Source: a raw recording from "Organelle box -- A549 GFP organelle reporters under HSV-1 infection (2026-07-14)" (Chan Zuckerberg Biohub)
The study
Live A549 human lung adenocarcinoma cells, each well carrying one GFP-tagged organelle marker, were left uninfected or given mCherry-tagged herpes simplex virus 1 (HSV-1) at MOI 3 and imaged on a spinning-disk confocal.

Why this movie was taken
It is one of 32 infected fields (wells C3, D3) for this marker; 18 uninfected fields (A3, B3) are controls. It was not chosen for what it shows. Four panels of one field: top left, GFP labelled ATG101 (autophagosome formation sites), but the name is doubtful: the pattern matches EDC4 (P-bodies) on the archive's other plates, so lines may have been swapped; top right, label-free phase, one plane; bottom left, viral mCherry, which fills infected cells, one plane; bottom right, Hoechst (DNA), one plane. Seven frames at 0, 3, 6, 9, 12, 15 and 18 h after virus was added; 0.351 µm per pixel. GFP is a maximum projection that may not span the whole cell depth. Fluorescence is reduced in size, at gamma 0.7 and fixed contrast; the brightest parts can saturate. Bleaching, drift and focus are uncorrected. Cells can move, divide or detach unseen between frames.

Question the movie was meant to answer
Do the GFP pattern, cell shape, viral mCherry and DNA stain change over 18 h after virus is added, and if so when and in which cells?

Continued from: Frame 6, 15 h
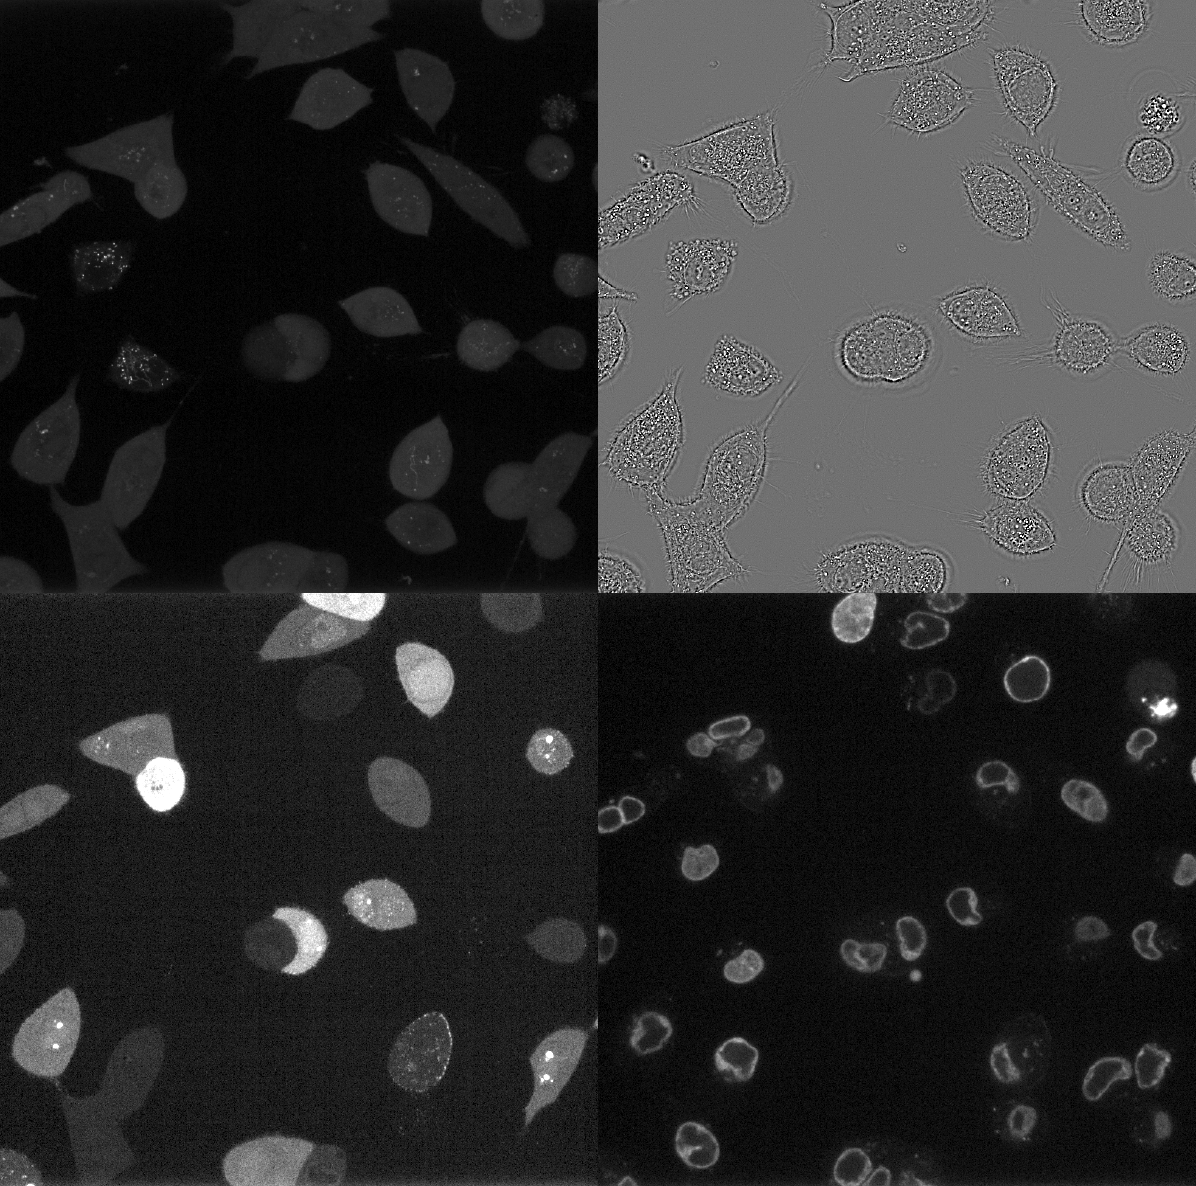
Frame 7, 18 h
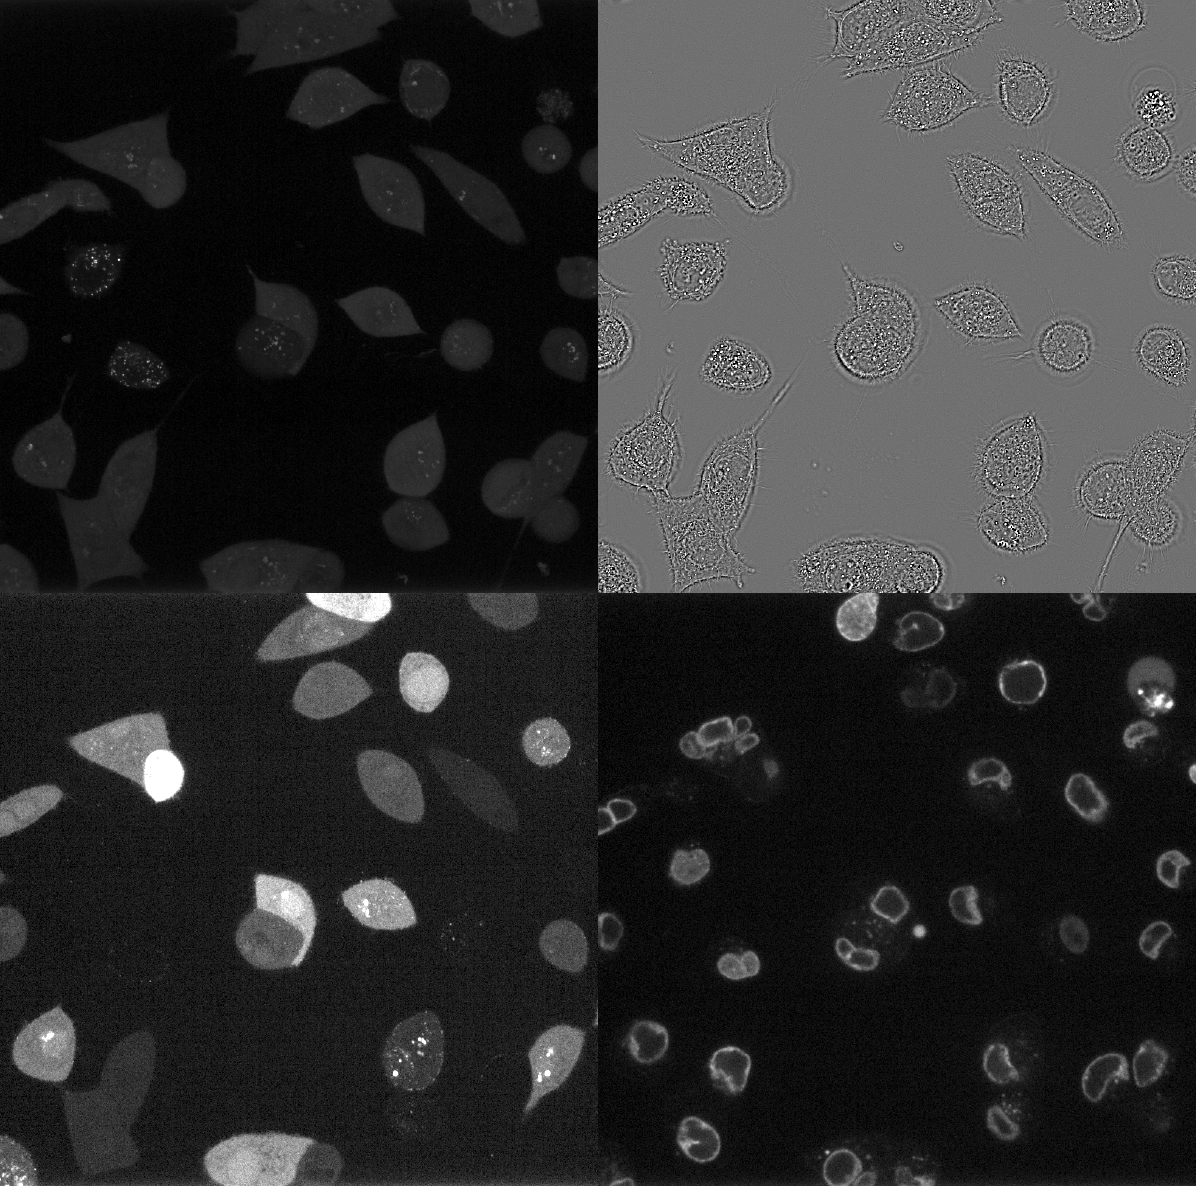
The virus is still recruiting cells late, with chromatin clearing before or alongside reporter onset. The remaining spindle cell right of the midline becomes faintly mCherry-positive as its filled nucleus opens to a rim. A negative cell at the right edge has also hollowed its nucleus. The dimmer partner in the central pair brightens and has two rimmed nuclear profiles, as expected of the formerly triangular, two-nucleus cell; its boundary with its neighbour stays sharp, arguing further against fusion. Its GFP, smooth at 15 h, now forms a cluster of bright granules.

The weak positive with edge puncta now holds clustered mCherry foci inside its outline. Similar foci grew in other cells already making mCherry, so build-up of its own viral product is as plausible as uptake of bound virus or debris, and a focus shift could contribute. The hollowed cell just below it gains puncta and a faint haze, consistent with a lagging reporter. Faint puncta also lie over the balled former spindle cell, whose tether is gone, and a few at the edge of the lower granule-bearing cell. Both keep filled nuclei without clear diffuse mCherry, so particles may reach cells without productive expression.

Few cells have visibly died. GFP granules persist, smaller and dimmer, in both granule-bearing cells. Diffuse GFP is down by nearly half since 0 h, in positive and negative cells alike, while uninfected cells hold theirs.

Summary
HSV-1 delivers its genome to the nucleus, expresses its genes and remodels host chromatin. In these A549 cells the steps began at very different times in different cells. At 0 and 3 h no cell had detectable viral mCherry, though several had retracted by 3 h. At 6 h three to five cells were positive or barely so. Clear positives rose to about twelve at 9 h (plus three faint), twenty at 12 h and 24 at 15 h, with one or two more by 18 h, of roughly 35 cells.

From 9 h, infected nuclei lost interior Hoechst and kept a rim, and in some cells mCherry was enriched inside. This is probably viral replication compartments displacing chromatin (PMC6832731). By 15 h one upper-right nucleus was a nearly complete ring. Late starters could come from the inoculum or from secondary infection. Retraction and rounding were early and widespread, but some infected cells re-elongated. One mCherry-negative cell fragmented its DNA by 9 h, probably by apoptosis; few others visibly died. Two uninfected fields gained nuclei; this one did not.

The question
The movie answers most of it. Viral mCherry and DNA clearly change in most cells: mCherry appears from 6 h, and chromatin clearing from 9 h, mainly in positive cells (9–18 h frames). No such clearing appeared in the two uninfected fields.

Cell shape changes from 3 h, in mCherry-positive and -negative cells and sometimes reversibly. Cells covered about 55% of the field at 0 h and 27% at 18 h, and three other infected fields also shrank, while the two uninfected fields spread to above 90%. Retraction is therefore linked to infection and begins before the reporter. Turn-down of adhesion genes dependent on the viral vhs nuclease, known from fibroblasts (PMC7925104), is a candidate cause.

GFP changes too, less specifically. Diffuse signal falls by nearly half by 18 h, in negative cells as well, but not in uninfected fields, so bleaching alone cannot explain it; bleached protein not being replaced under viral host shutoff would fit. From 12 h puncta in many positive cells gather into clusters or strings beside the nucleus, not seen in the uninfected fields; one mCherry-negative granule-bearing cell also forms strings, and motion during the stack may draw some. The large granules of two cells become smaller from 3–6 h and later dimmer, without mCherry. Nothing here decides between ATG101 and EDC4.

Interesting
1. Both granule-bearing cells stay without diffuse mCherry and keep filled nuclei to 18 h, and two granule-bearing cells in a field of well D3 also stay negative. Such cells exist in uninfected wells, so a pre-existing state might restrict virus, or these cells may simply have escaped. Confidence is low: several granule-free cells also stayed negative. Test: score granules at 0 h against later mCherry across all 32 fields, then stain for viral immediate-early proteins.

2. Two lower-right cells have hollowed nuclei at 15 h without diffuse mCherry; by 18 h one gains a faint haze and puncta, while the other stays negative. The reporter may lag or be lost from some viral genomes. Absence of hollowing in two uninfected fields makes a non-viral cause unlikely. I am confident of the pattern in this plane, not of the cause. Test: stain ICP4, ICP8 and viral DNA, with uninfected controls.

3. One weakly positive cell carries fine mCherry specks from 9 h, along its edge at 12 and 15 h, and clustered foci within its outline at 18 h. Uptake, exit, build-up of its own viral product or a focus shift are all possible. Confidence is low. Test: minute-scale z-stacks with capsid and endosome markers, with and without endocytosis inhibitors.

